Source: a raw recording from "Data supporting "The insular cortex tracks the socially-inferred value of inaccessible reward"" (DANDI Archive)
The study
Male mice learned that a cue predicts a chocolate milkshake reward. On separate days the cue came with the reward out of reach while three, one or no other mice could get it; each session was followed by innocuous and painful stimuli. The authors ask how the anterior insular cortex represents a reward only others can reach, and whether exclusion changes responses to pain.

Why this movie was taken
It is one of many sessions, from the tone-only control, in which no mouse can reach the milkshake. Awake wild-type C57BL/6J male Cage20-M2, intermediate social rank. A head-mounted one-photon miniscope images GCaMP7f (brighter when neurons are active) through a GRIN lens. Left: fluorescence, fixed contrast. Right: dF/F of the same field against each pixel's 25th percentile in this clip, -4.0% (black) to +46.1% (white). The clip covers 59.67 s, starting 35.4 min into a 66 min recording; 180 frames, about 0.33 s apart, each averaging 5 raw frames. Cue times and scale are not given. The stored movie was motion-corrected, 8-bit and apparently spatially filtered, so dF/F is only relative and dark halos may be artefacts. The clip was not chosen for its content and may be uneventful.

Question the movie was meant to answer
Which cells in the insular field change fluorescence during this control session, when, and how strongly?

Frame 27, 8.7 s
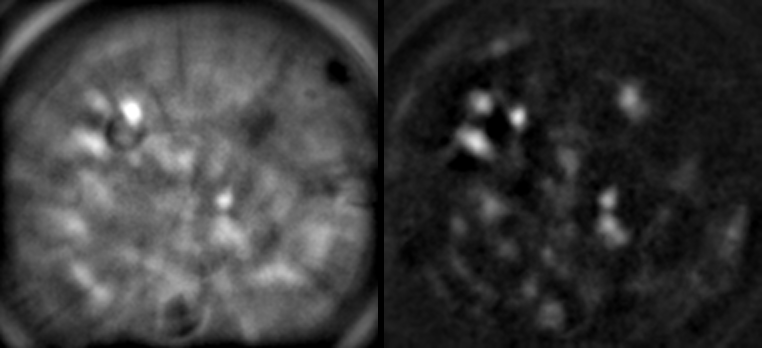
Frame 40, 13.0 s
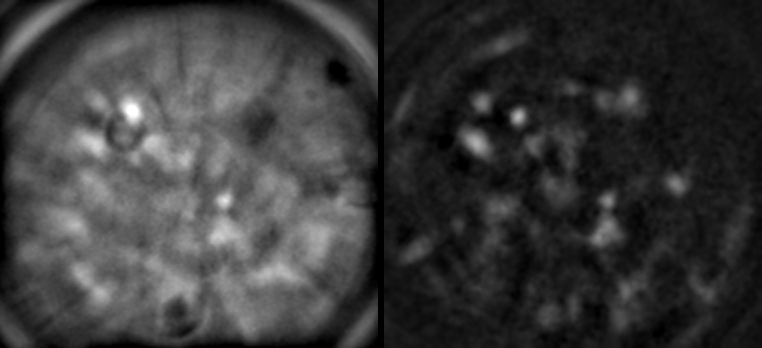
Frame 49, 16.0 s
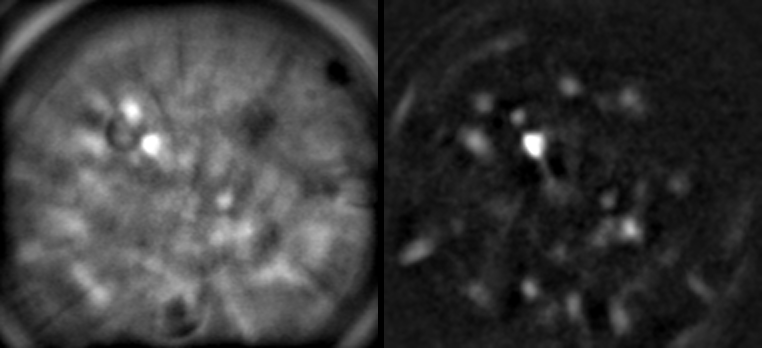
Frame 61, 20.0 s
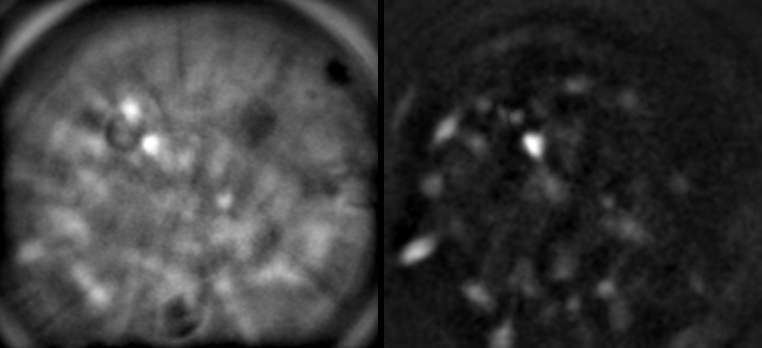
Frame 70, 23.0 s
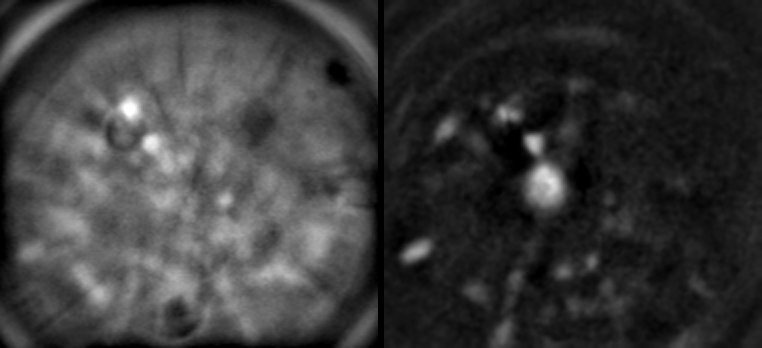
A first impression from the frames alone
The same pair of sites is co-active in two episodes about 45 s apart. Seen: the lower upper-cluster cell is bright at 8.3-11.7 s while a broad source below it is active, clearest near 10 s. By eye, this broad source occupies the same place as the 'round neuron' that appears at 53.7-54.3 s, a link the notes did not make. The same cluster cell is active again by 56 s. Inference: two members of a small ensemble, or cells sharing an input, may be recruited together repeatedly. The order seems reversed the second time (cluster cell first near 8.7 s, round source first near 54 s), which argues against a fixed one-way drive. One repeat among many active sources could be chance, and the differing apparent size could mean different cells at one site.

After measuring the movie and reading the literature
Two brain spots brighten together twice, possibly by chance
In one mouse's insular cortex, two nearby spots were bright together in two episodes about 50 seconds apart, but about one in ten recorded sites from other mice, which shared no events with this one, overlapped with these spots just as often, so the repeat is not evidence of a link.

The test that would settle this, recurrence over the full 66 min against cues and movement, cannot be run here. What follows concerns one pair, two episodes and one minute.

The observation is real. The lower cell of the upper cluster (A) climbs in steps at 4.2, 5.2 and 7.8 s to 37% dF/F, decays, and climbs again at 54.8 s to 20%. A broad source 35 pixels below (B) climbs at 3.5 and 9.5 s to about 22%, returns to baseline, and climbs at 53.5 s to 37%. Displacement is at most 0.3 pixel, and a dark gap separates the two sites in both episodes.

The sites are mostly, not exactly, the same. Footprints overlap by 0.59 and 0.57. B's centre moves several pixels, partly because a neighbour contributes early, and an 8-part NMF put much of A's second episode in another component. B's core is nevertheless active both times.

The claimed reversal is only in the peaks. B's leading onset precedes A's by about 1 s in both episodes, while A leads the second burst of the first.

Are they recruited together? I compared A and B with 232 sites from other mice, which share no events with this clip. Of these, 12.5% have two co-active episodes with A and 9.5% with B; 13% and 9% correlate as strongly as A and B do. Within the movie 33 of 1066 pairs recur (3.1%), against 4.4% across movies. Time-shifting gives p=0.13 for dF/F, and 45 pairs share two onsets against 47 expected. No excess of recurring pairs appears in any of six movies.

Some measurements point the other way. Rise-rate correlation gives p=0.043, uncorrected. A and B are the only 2 of 49 sites rising in both chosen windows, against 0.86 expected. Only 2.2% of foreign sites share two onsets with B at one setting, though A-B itself drops to one match at stricter settings. The shift test would miss about 31% of simulated pairs sharing two of four onsets, so real coupling is not excluded.

The 50 s gap fits the 40-60 s trial interval; a shared cue response is plausible but untested. Cause and mechanism are therefore inference.

In the passages found, the source paper does not report pair recurrence. The nearest opened paper, PMC8376248, already shows recurring cortical ensembles above shifted surrogates. Nothing new is established. I judge chance coincidence most likely.

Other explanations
Shared task, behaviour or state input (about 20%; untested). Methods give 40-60 s between trials, a 10 s tone and 15 s of clear glass, so 50 s fits two consecutive trials. Against: no field-wide onset burst, and the other sites rising with the pair differ between the windows. Cue times are absent.

Specific ensemble or connected pair (about 8%; untested). For: two recurrences, B leading by about 1 s at both leading onsets, the p=0.043 and 2 of 49 results. Against: A leads the second burst, unequal amplitudes (A 37 then 20%; B 22 then 37%), foreign sites match about as often by episodes.

Optical mixing or different cells at one site (about 7% as main cause). For: B's centre shift, incomplete overlaps, NMF splitting A, C bordering A. Against: shared cores, distinct A and B time courses, a dark gap between them. Partial contamination is likely.

Motion, bleaching, splicing (<1%). Measured; not supported.

Processing. Averaging five frames and the per-clip 25th-percentile baseline cannot create two separated rises but blur onsets to about 0.33 s. The authors' spatial filter can create dark halos and may explain A's 46-50 s dip. One-photon projection through depth can merge cells at a site. Excerpting one minute from 66 makes a single repeat uninterpretable.

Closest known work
PMC8376248 (opened, passages), the nearest: Long-term stability of cortical ensembles. Same: recurring co-active cortical neurons, tested with circular-shift surrogates. Differs: visual cortex, two-photon, 5-min recordings repeated over weeks, ensembles above chance; here no clear excess. Left as new: nothing beyond one unproven example in insula.

PMC7529241 (opened, passages): agranular insular ensembles in social exploration. Same: region, microendoscope. Differs: cells defined by behaviour, not pair recurrence.

PMC5871355 (abstract in search only): CNMF-E; background and spatial overlap as the one-photon confound.

PMC12132339 (source, passages): response clusters; no pair recurrence found.

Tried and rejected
- Local NMF (6 and 8 parts): merged A and B in episode 1 and, at 8 parts, split A by episode. Not stable enough to demix; counts mildly against one fixed source at A.
- Seeking a cue time from light level or onset bursts: none clear.
- Same mouse's one-mouse session: sites nearly silent; their rise correlation was 0.13, p=0.09.
- Noisy copy of A as control: too easy, so replaced by simulated partial sharing.
- Exponential decay fits: implausible negative baselines, not used.

